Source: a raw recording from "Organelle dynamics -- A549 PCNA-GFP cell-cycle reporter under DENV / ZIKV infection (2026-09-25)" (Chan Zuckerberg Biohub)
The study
A raw imaging collection of live A549 human lung adenocarcinoma cells endogenously tagged with PCNA-GFP, a reporter of the cell cycle (DNA replication foci in S phase). Cells were left uninfected (well C2) or infected at MOI 5 with dengue (C3) or Zika virus (C4), 33 fields per condition, 70,000 cells seeded per well.

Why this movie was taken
It is one of the dengue fields, recorded for comparison with the other conditions; it was not chosen for what it shows and may be uneventful. Left panel: PCNA fluorescence (white). Right panel: label-free phase of the same field, one plane. No channel reports which cells are infected. 91 frames, 30 min apart, from 3 to 48 h after infection; 0.227 µm per pixel. Fluorescence is a projection that may not span the cells' whole depth, shown with gamma 0.55 and fixed contrast; the brightest parts can saturate. Bleaching, drift and focus are uncorrected. Fields of one well can overlap, so they are not independent replicates. Machine-predicted nucleus and membrane channels are not shown.

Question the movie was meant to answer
Over 3 to 48 h after dengue virus was added, do PCNA signal, cell division, cell shape or cell number change in this field, and if so when and in which cells?

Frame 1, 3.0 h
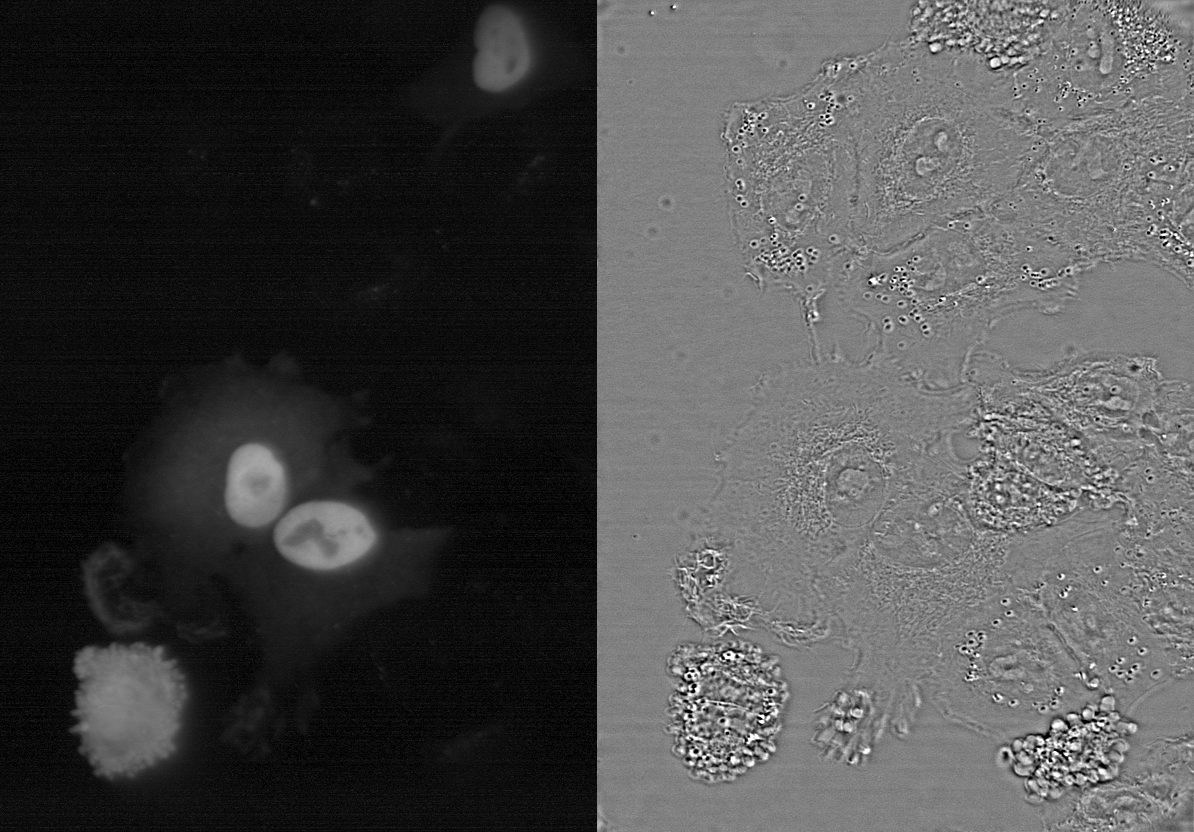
These A549 cells are spread lung-cancer epithelial cells growing as a loose patch with open substrate beside it. PCNA, the sliding clamp that holds polymerases on DNA, reports their cycle: it is spread evenly through the nucleus in G1 and G2, gathers into replication foci in S phase, and disperses through the cell once the nuclear envelope breaks down. Dengue replicates on ER membranes in the cytoplasm, so any effect on the cycle would be indirect. At 3 h, entry and first translation are probably under way, but nothing here identifies infected cells.

Only a minority of cells carry clear signal. Phase shows many flat cells with nuclei and nucleoli but almost no PCNA-GFP, probably because tagging or expression is mosaic, though low PCNA in non-cycling cells could contribute. Two adjacent labelled nuclei are smooth apart from nucleolar gaps, with no distinct foci, which fits G1 or G2; a third, at the patch's upper edge, looks similar but dimmer.

One rounded body has PCNA throughout, a surface covered in short blebs and, in phase, a fine line across its middle. The line raises the possibility of two daughters pressed together after a division just before filming; a single cell still attaching, or a dying one, is not excluded. Other knobbly, unlabelled cells or remnants are already present, too early to blame on viral replication. Many flat cells also hold small refractile vesicles or droplets.

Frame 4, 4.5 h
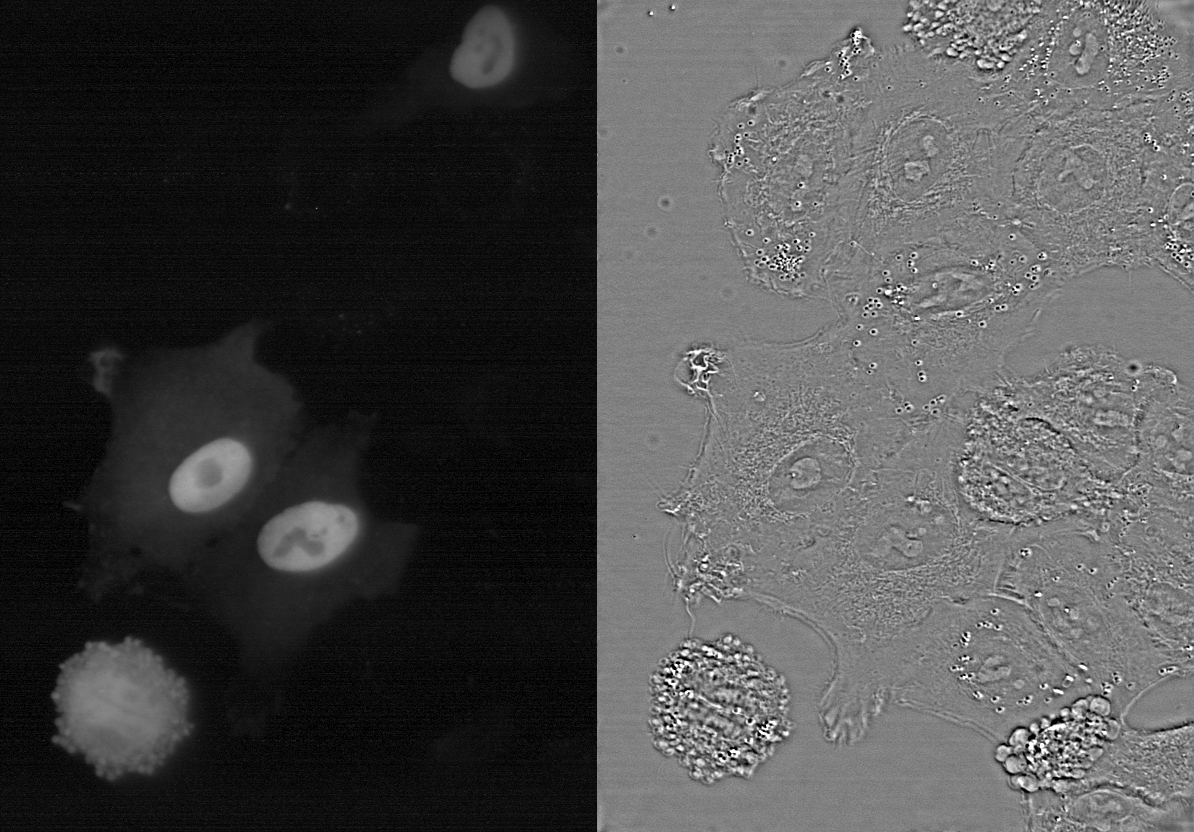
The flat cells are crawling and remodelling their edges rather than progressing visibly through the cycle. The left-hand labelled cell probes the open substrate with ruffles, its thick folds fading from the lower margin and reappearing at the upper corner by 3.5 h, with another low on the margin by 4.5 h. Its nucleus turns and shifts outward, away from its neighbour, as expected if actin-driven protrusion and contractility pull the cell body along. PCNA shows faintly in these folds, probably because its small cytoplasmic pool is thicker there. Above it, cell margins have spread to close most of a small gap.

All three labelled nuclei keep smooth PCNA and open no replication foci, so none visibly enters S phase. The blebbed body becomes rounder without spreading, and the fine line across its middle persists in phase at 3.5–4 h. A recently divided pair would look like this: in uninfected cells of this line, new daughters re-spread as blebbed bodies with PCNA still dispersed, though they flatten within about 3–4 h of mitosis. Slow attachment or early dying remains possible. None of this can be assigned to dengue.

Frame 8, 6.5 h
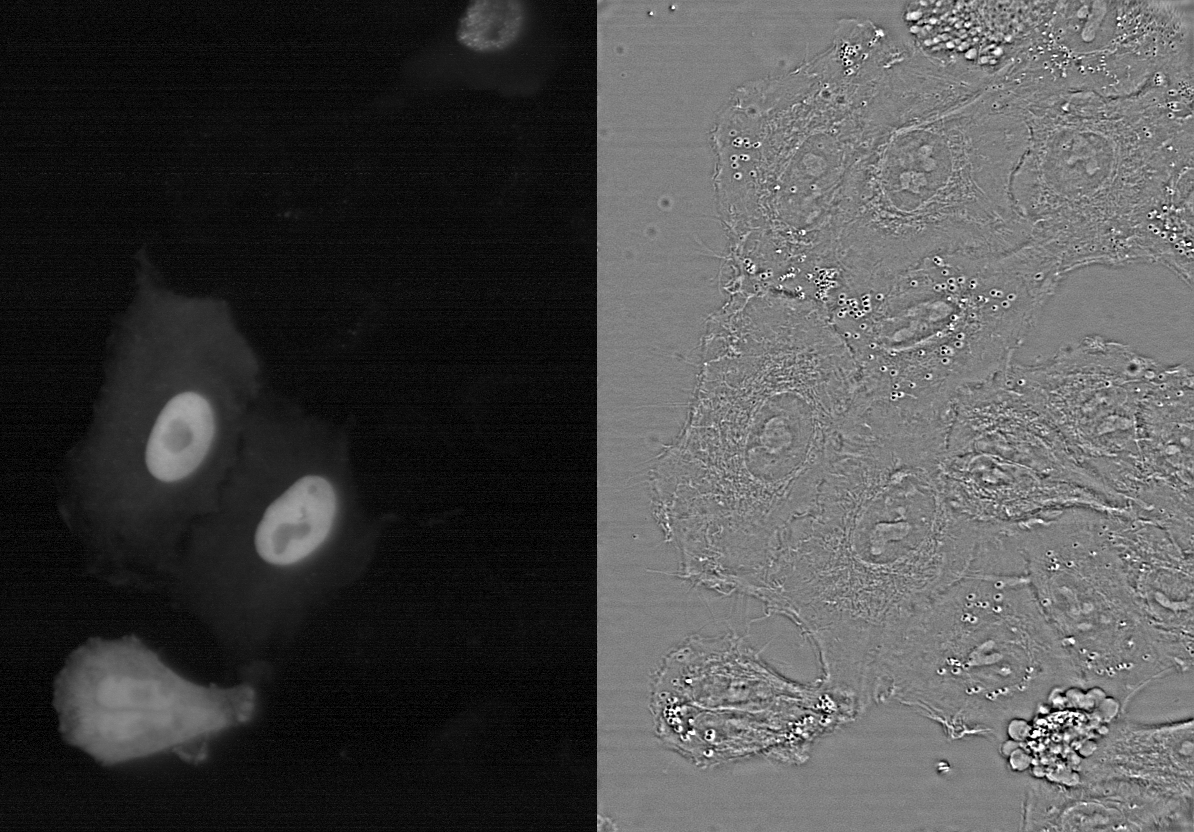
The blebbed body is gaining adhesion: from 5 h its blebs thin out, and it sends a process toward the labelled pair, reaching their margin by about 6 h as it flattens into a wedge. Cells committed to death rarely spread and polarise, so dying becomes unlikely. Inside, PCNA resolves from 5 h into two slightly brighter bodies split by a dark line that deepens to 6.5 h and follows the line seen in phase. They are probably two nuclei, in either two apposed daughters or one binucleate cell, though no division was filmed. PCNA remains high in the cytoplasm. An unlabelled rounded cell inside the patch flattens similarly, while the coarsely blebbed one near the lower edge stays round.

The upper labelled nucleus, smooth through 6 h, turns speckled by 6.5 h while its outline stays as sharp as before, fitting PCNA loading onto replication foci as S phase begins. It is the first labelled nucleus here to do so. The labelled pair stays smooth. The left cell's ruffle advanced upward and closed the gap to its neighbour. Nothing here points specifically to dengue.

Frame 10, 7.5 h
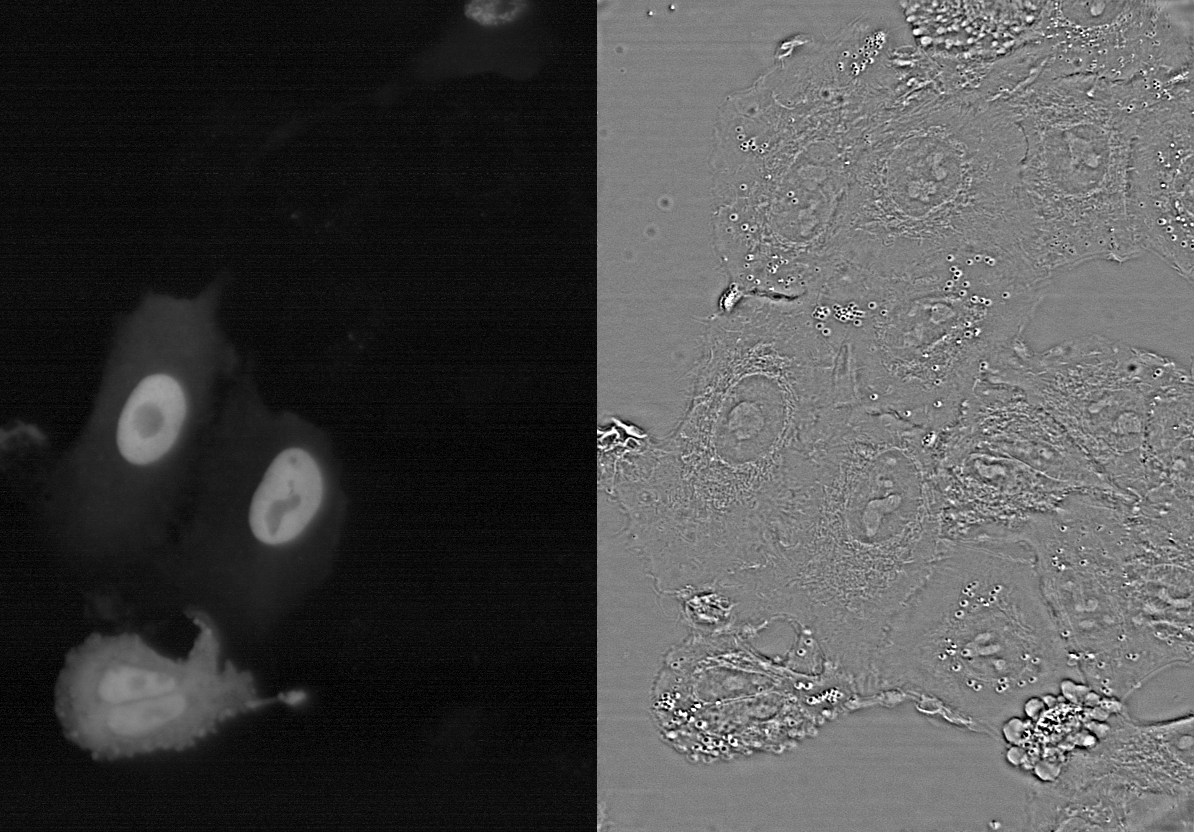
The former blebbed body keeps flattening. Its two PCNA-rich bodies now show nucleolus-like gaps and a clearer border against the cytoplasm, so they are most likely two nuclei. Whether they share one cytoplasm is unclear: PCNA surrounds both, but the dark line between them persists, as two tightly pressed daughter cells would produce. The sharper nuclear contrast could mean PCNA import, as expected when a cell returns to G1 after mitosis, but thinning of the overlying cytoplasm could produce it without any import. By 7.5 h this body has also sent one arm up toward the labelled pair and a thin, bulb-tipped process along the neighbouring margin.

The left labelled cell protrudes into open substrate: a ruffle folds up at its lower outer corner at 7 h, and by 7.5 h the ruffling edge lies farther outward, with the nucleus shifting the same way. Its partner's nucleus turns, and both keep smooth PCNA. The upper labelled nucleus stays patchy, which supports S phase, but it is leaving the field. No cell divides, and motility continues without any recognisable dengue effect.

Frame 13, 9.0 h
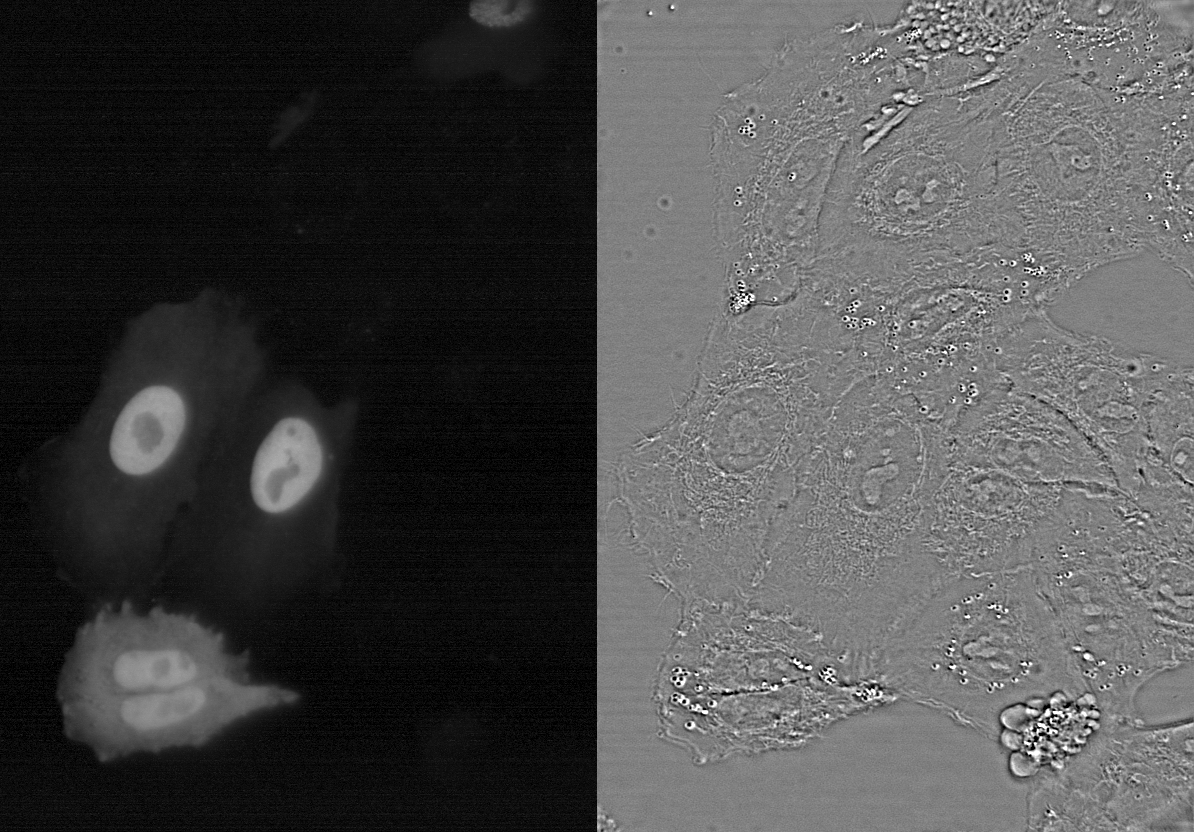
The former blebbed body moves from re-attachment to full spreading. Its upward arm and main body merge by 8 h into one broad sheet against the labelled pair, and short spikes replace the blebs, as expected when actin protrusion takes over from cortical contraction. The thin process thickens into a tapered tip.

The seam between its two nuclei darkens by 8.5 h and runs most of the body's length in phase, and PCNA dims along part of the same line. This favours two closely apposed sister cells, probably from a division before filming, over one binucleate cell, though a surface fold could mimic a border. Both nuclei lack clear foci, consistent with G1.

The left cell's outer ruffle flattens by 8 h. Near the upper margin, a fold with faint PCNA appears by 8.5 h, probably the far lamella of the upper labelled cell. The pair's nuclei stay smooth, and no new division or dengue-specific change appears.

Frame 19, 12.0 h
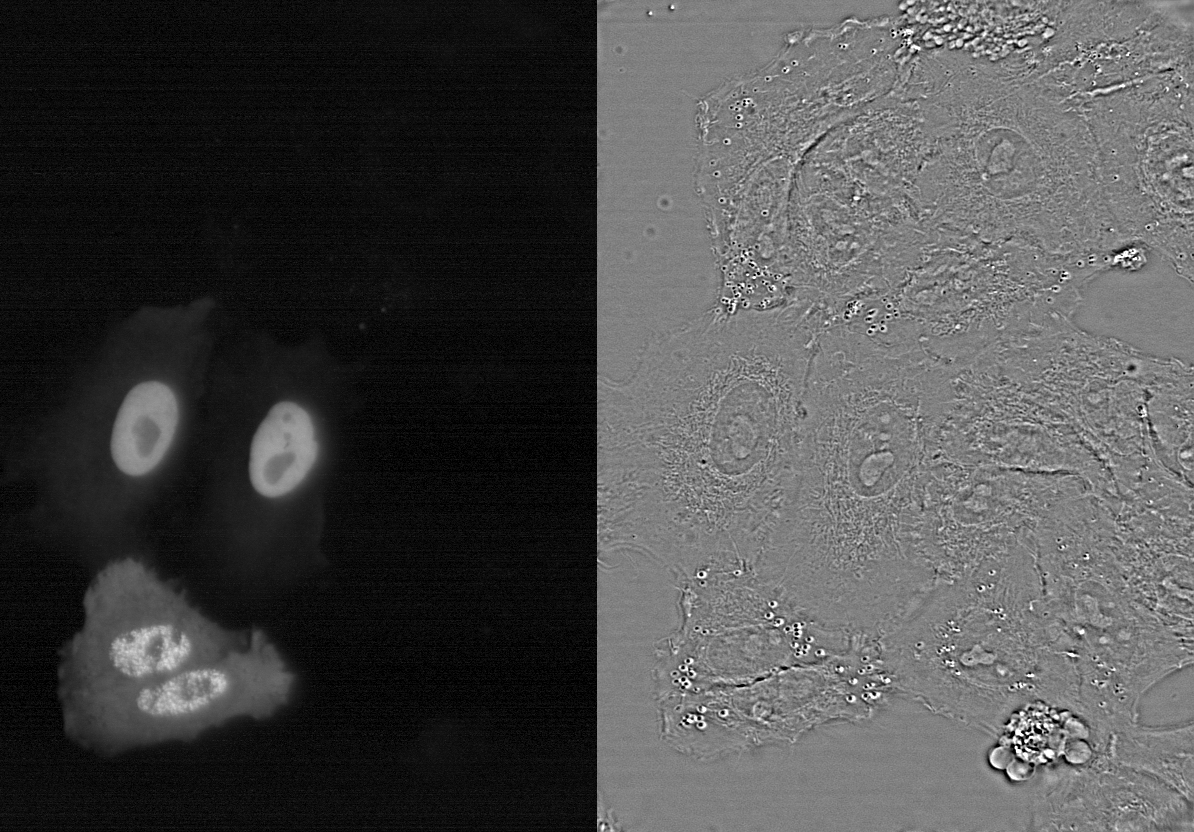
The two nuclei of the former blebbed body enter S phase: PCNA, smooth in both through 10 h, gathers into many foci in the upper nucleus by 10.5 h and in the lower by 11 h. The clamp is probably being loaded at replication forks as origins fire. Widespread, persistent foci in both nuclei fit this better than DNA repair. Their earlier smooth state was therefore most likely G1. The near-synchrony fits sister cells or a binucleate cell; the lag slightly favours sisters, because nuclei sharing cytoplasm usually start together.

In the upper patch, an unlabelled flat cell rounds by 11 h, held by retraction fibres. By 11.5 h it has re-flattened, and two nucleus-like regions lie where one had been, so it probably divided within about an hour.

The labelled pair stays smooth, in G1 or G2. The upper labelled nucleus has left view. At 12 h, these cells still start replication and probably divide, though their infection status is unknown.

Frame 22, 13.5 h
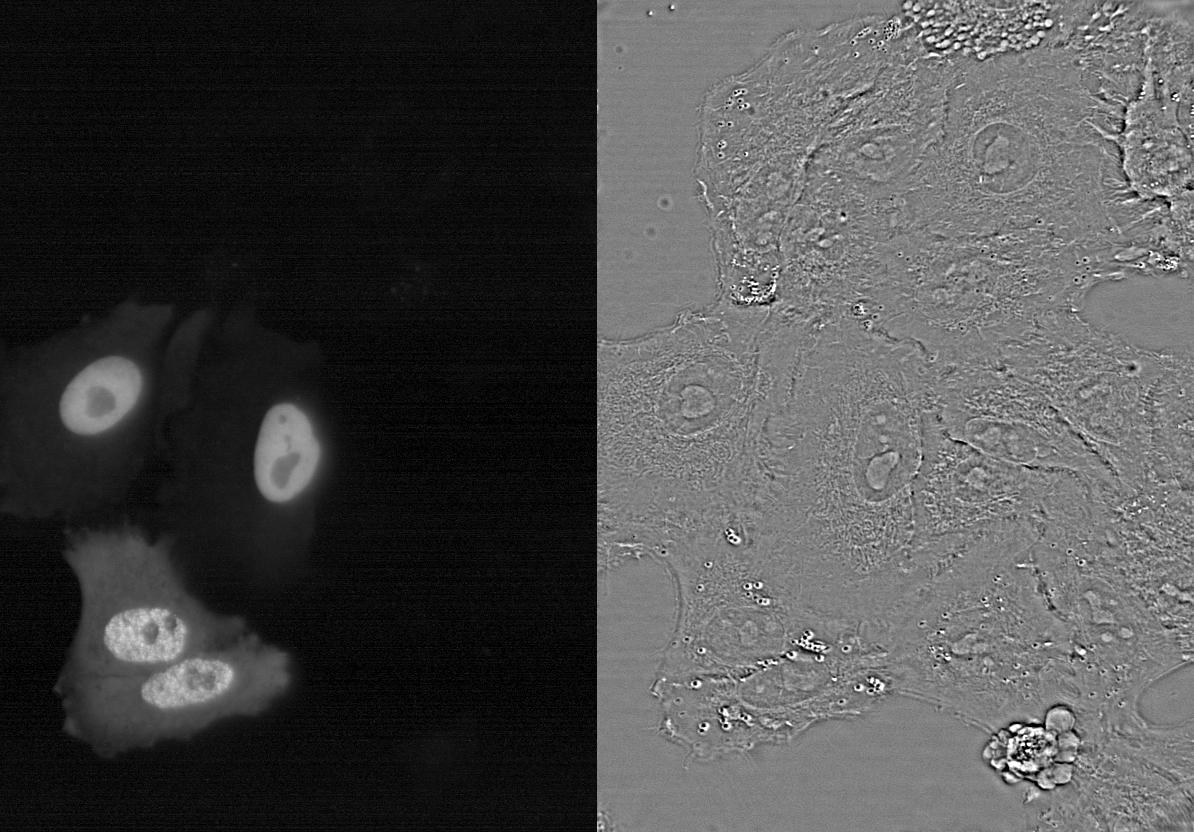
The two replicating nuclei move further into S phase. Their PCNA, clumped around broad gaps at 12 h, spreads by 13.5 h into finer, denser foci that fill more of each nucleus outside the nucleoli, and the upper nucleus looks larger and rounder. More origins firing across euchromatin, typical of early S, would explain this, though flattening or focus could contribute. Both nuclei change together. Their shared sheet has also extended a spiky-edged arm up toward the left labelled cell by 12.5 h, so replication does not stop migration.

That left cell migrates outward: its nucleus turns and moves away from its partner, leaving a faint PCNA-bearing strip near their upper contact, probably overlapping lamella. Both nuclei stay smooth.

In the upper patch, an unlabelled cell contracts sharply between 13 and 13.5 h, leaving retraction fibres. It may be rounding for mitosis or simply detaching. The coarsely blebbed cell keeps reshaping its blebs without re-spreading. Nothing distinguishes a dengue effect.

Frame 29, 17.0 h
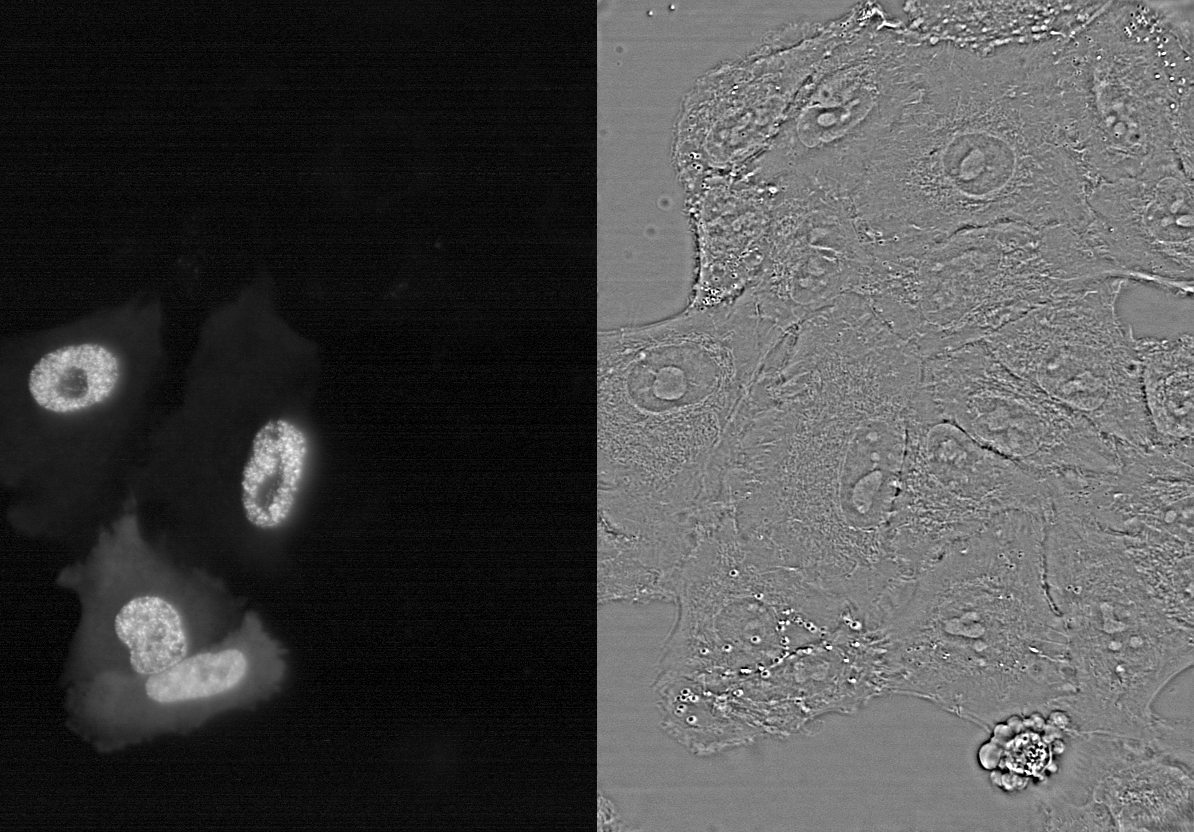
The labelled pair starts replicating DNA. PCNA is smooth in both nuclei at 14 h, shows fine dots in both by 14.5 h and is gathered into sharp foci by 15 h, as expected when the clamp is loaded onto newly fired forks. Their long smooth phase was therefore most likely G1, not G2. Such close synchrony suggests sister cells, though their birth was not filmed.

The two lower nuclei continue S phase and press together, the upper one narrowing toward the contact. By 17 h PCNA is nearly smooth in the lower nucleus but still speckled in the upper. The lower may be leaving S phase, but about 6 h is rather short, and defocus could blur its foci.

At the upper patch edge, an unlabelled cell, flat at 15 h, is round by 16 h with a central band resembling a metaphase plate. Two daughters lie there at 16.5 h and have largely flattened by 17 h, a normal pace. S-phase entry and division thus continue 14–17 h after dengue was added, in cells of unknown infection status.

